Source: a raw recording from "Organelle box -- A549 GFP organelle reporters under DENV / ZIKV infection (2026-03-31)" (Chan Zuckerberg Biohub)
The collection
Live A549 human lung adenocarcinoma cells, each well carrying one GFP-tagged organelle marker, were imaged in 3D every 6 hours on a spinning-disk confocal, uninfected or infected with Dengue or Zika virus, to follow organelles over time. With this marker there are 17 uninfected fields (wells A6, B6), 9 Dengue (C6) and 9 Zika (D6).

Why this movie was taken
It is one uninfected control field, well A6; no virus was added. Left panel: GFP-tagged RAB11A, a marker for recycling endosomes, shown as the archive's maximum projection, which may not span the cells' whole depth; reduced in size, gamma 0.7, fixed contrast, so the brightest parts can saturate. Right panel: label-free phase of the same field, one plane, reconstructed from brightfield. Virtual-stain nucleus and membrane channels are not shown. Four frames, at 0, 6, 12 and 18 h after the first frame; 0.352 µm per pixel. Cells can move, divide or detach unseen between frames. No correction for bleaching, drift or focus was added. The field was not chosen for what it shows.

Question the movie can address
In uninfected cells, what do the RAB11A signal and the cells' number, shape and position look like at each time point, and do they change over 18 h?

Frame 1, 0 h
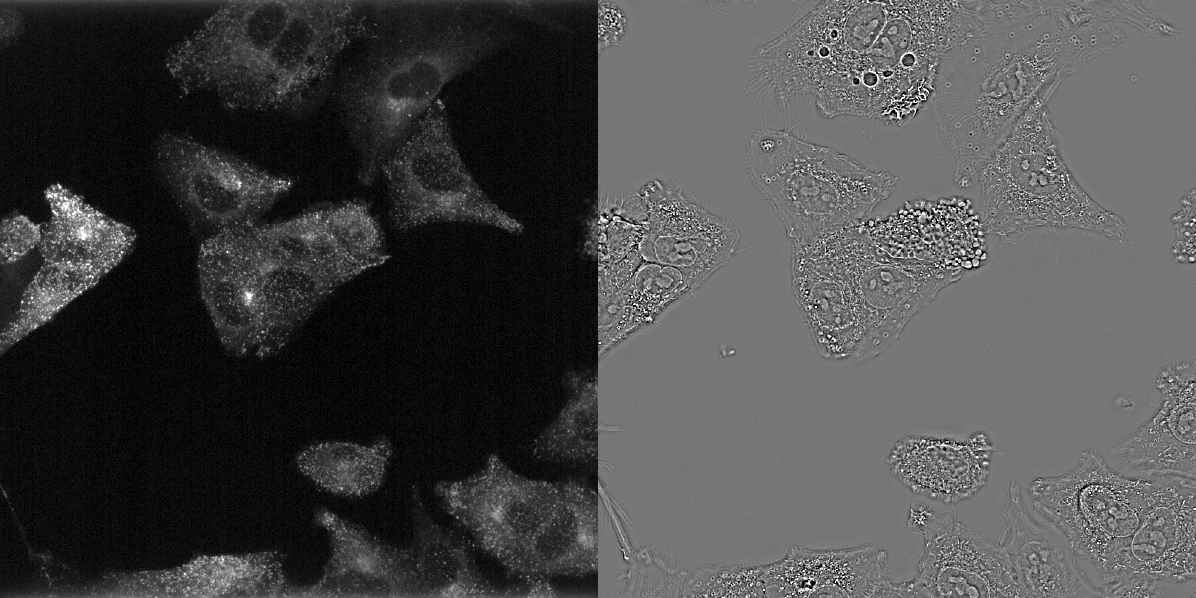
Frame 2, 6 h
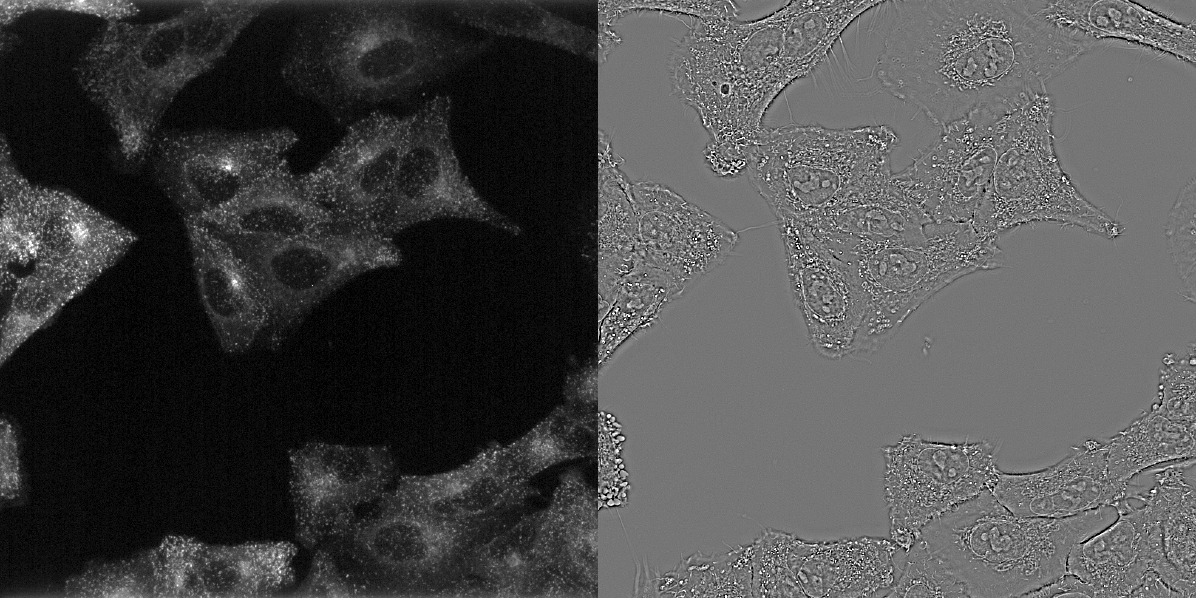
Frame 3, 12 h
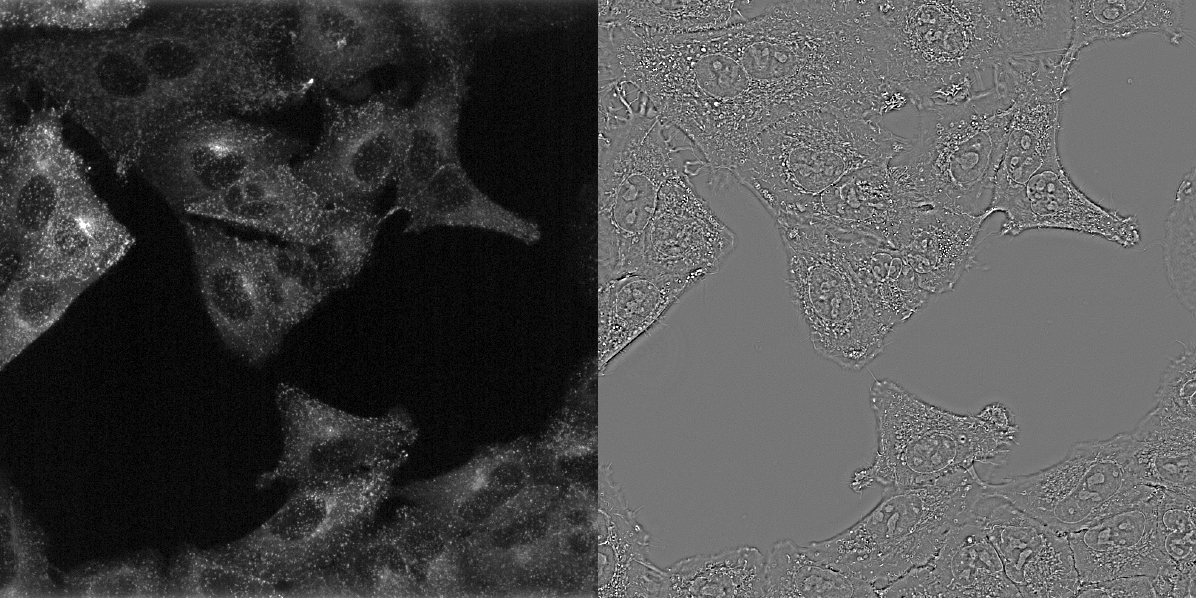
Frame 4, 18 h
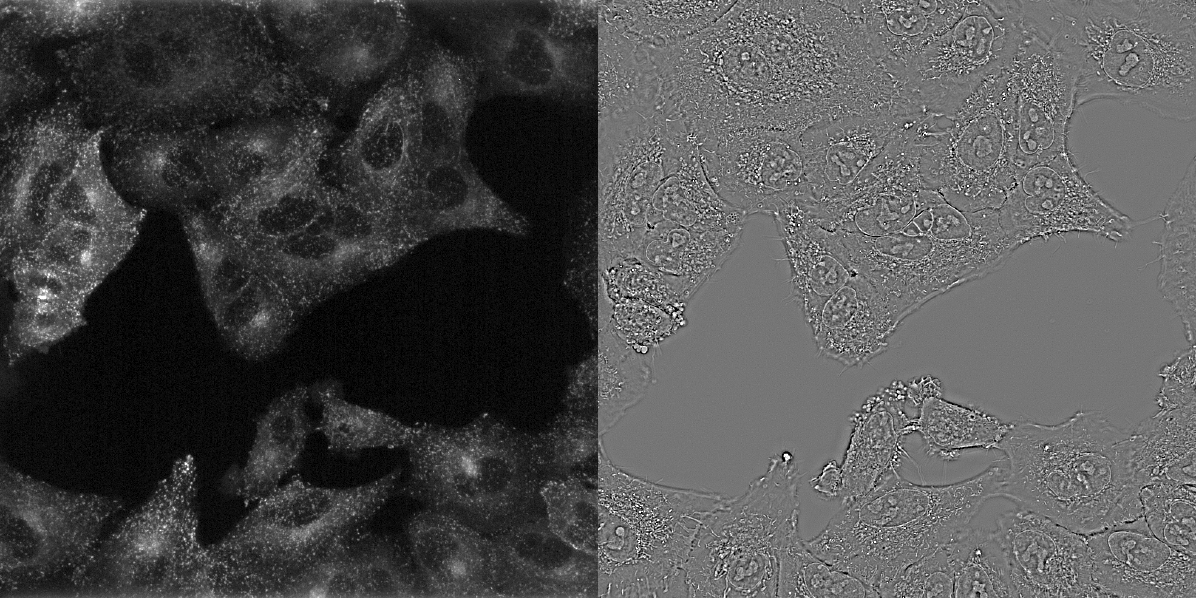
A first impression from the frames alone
RAB11A clusters sit on the outer sides of nuclei in spread pairs but face each other in the compact pair. Seen: at 18 h the upper central pair holds one cluster to the left of its left nucleus and one above and to the right of its right nucleus. The lower-tip pair holds one cluster up and left of its nuclei and one down and right. Both arrangements look roughly mirror-symmetric and point away from the partner. The compact blebbing pair has its bright foci facing each other across the shared border. Known: recycling endosomes gather around centrosomes, and centrosomes can move toward the bridge before abscission. Inference: the pairs may be at different stages, with the compartment facing the bridge while the cells are compact and lying distally once they respread. If so, the side of the nucleus on which RAB11A sits could time a pair after division. Only three pairs, none seen dividing, and a projection can misplace a cluster relative to its nucleus.

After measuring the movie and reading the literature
Endosome clusters often point away from neighbouring nuclei
In 9 of 13 presumed sister-cell pairs the recycling-endosome clusters both lie on the half of the nucleus away from the partner, but 8 of 17 ordinary neighbour pairs do the same and the facing arrangement was found in only one pair, so the position is not shown to time division.

What could not be tested comes first. The fields are sampled every 6 h, so no pair is followed from bridge to respreading, and no centrosome, midbody or membrane label is shown. The one decisive comparison available, sisters against other neighbours, did not separate them in 4 of 5 analysis settings.

RAB11A marks recycling endosomes, which usually cluster beside the nucleus near the centrosome (established knowledge; not shown here). The first reader saw clusters pointing outward in two spread pairs and facing in a compact pair at 18 h. All 3 are there: cos -0.92/-0.49 and -0.82/-0.62 for the spread pairs, +0.99/+1.00 for the compact pair. The compact foci are two separate maxima, not saturation. The upper and tip pairs stand where one nucleus lay at 12 h, so they are plausible sisters. The reader left out a left-edge pair that is side-on (-0.44/-0.45) and a right-hand pair that is outward (-0.96/-0.63).

I then counted 13 presumed spread sister pairs in four fields and two wells. Both clusters lie on the away half in 9 of 13 and clearly away in 5 of 13; mean cos -0.50, p=0.0015 against the area available. In 17 control neighbour pairs the figures are 8 of 17, 5 of 17 and -0.38, p=0.0066. The difference has p=0.193; across settings 0.125 to 0.199, but 0.034 with a 30 px search radius. Facing cells are rarer in sisters (1 of 26 versus 5 of 34, Fisher 0.22). These lean toward a weak sister effect, which stays open, but sisters are also slightly closer together and controls may hide sisters.

The time-order idea has direct counterexamples. A rounded doublet has lateral foci (-0.30/-0.24), and its presumed daughters give -0.70 and +0.96. A respread pair whose rounded mother was seen 6 h before gives +0.43/-0.33. An adjacent pair of unknown kinship is fully outward at 0 h and 6 h. Facing foci were thus found in 1 of 3 compact pairs. A telophase cell with RAB11A at its bridge agrees with known Rab11 behaviour, not with a later clock.

A maximum projection can displace a cluster lying above or below its nucleus and can make a side-on cluster look outward; it could alter single cells, and with nuclear crowding it could contribute to the lean seen in both groups.

The nearest papers opened show variable centriole travel to and from the bridge (PMC2893098) and Rab11-dependent movement toward it (PMC8933627). The record reports none of this and has no paper. What remains is an outward lean, probably cell geometry (inference), not a demonstrated clock.

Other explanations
(1) Clock: facing while compact, distal after respreading; about 7%. For: 1 compact pair facing; outward lean in spread pairs. Against: 0 of 2 other compact pairs face; one adjacent pair is outward at 0 h (-1.00, -1.00) and 6 h (-0.98, -0.97) and less so at 12 h (-0.95, -0.13), though its sisterhood is unknown; the respread pair whose rounded mother was seen is neither outward nor facing (+0.43, -0.33); presumed daughters of the rounded doublet are -0.70 and +0.96.
(2) Sister-specific outward polarity, without a clock; about 20%. For: sister mean is more negative than control in all 5 settings, significant in one (p=0.034), fewer facing cells (1 of 26 versus 5 of 34); sister pairs are slightly closer (52 versus 58 px), which could itself produce this. Controls may hide sisters, which would dilute a real difference. Against: p=0.125-0.199 in the other four.
(3) Projection or picking error: clusters above or below a nucleus have unreliable direction, and the finder sometimes took a bright neighbour's edge (overlay). Adds noise; could flip single cells, including borderline ones.
(4) Compact pair is stressed or dying, or one split cluster across an apparent border: not excluded; no bridge is resolved.

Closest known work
PMC2893098 (opened, passages; nearest): centrioles in dividing HeLa, MCF 10A, KP-7.7 leave the cell pole, often travel along the nuclear envelope toward the bridge, may return, and reach the bridge in about a third of MCF 10A, half of HeLa and no KP-7.7 cells. Same: variable distal and bridge-facing positions in daughters. Differs: centrin label, minutes resolution, not RAB11A, not A549. PMC8933627 (opened, passages): oldest centrosome moves to the bridge in a Rab11-dependent manner, Rab11 endosomes organised at the mother centriole; HeLa and zebrafish, pre-abscission. PMC3310825 and PMC8834581: abstracts only. Left as new: only RAB11A cluster angles in respread A549 neighbours, which did not separate sisters from controls. Searching was limited to 10 queries.

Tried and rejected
Lineage check: pair (160,410)/(205,415) of uninfected1_3, counted as sisters in checks, was already two cells at 0 h and was removed. A multinucleate cell and suspected kin, counted as control pairs earlier, were removed. Saturation as the source of the two compact foci: rejected (two maxima, 25 px >=250). Compact state as a predictor of facing: 1 of 3 scored compact pairs. Telophase cell of uninfected2_3 (12 h): RAB11A peak at the bridge itself (560,460), 2.8x cell median, so supports Rab11 at the bridge but has no separate nuclear-side foci to score; one of its presumed daughters at 18 h lies partly outside the field and was not scored as a pair. Rounded-doublet angles use cell centres because nuclei are not visible. Infected doublets looked at, no usable foci. Not tested: the other uninfected fields not offered, focus depth, true cell outlines.

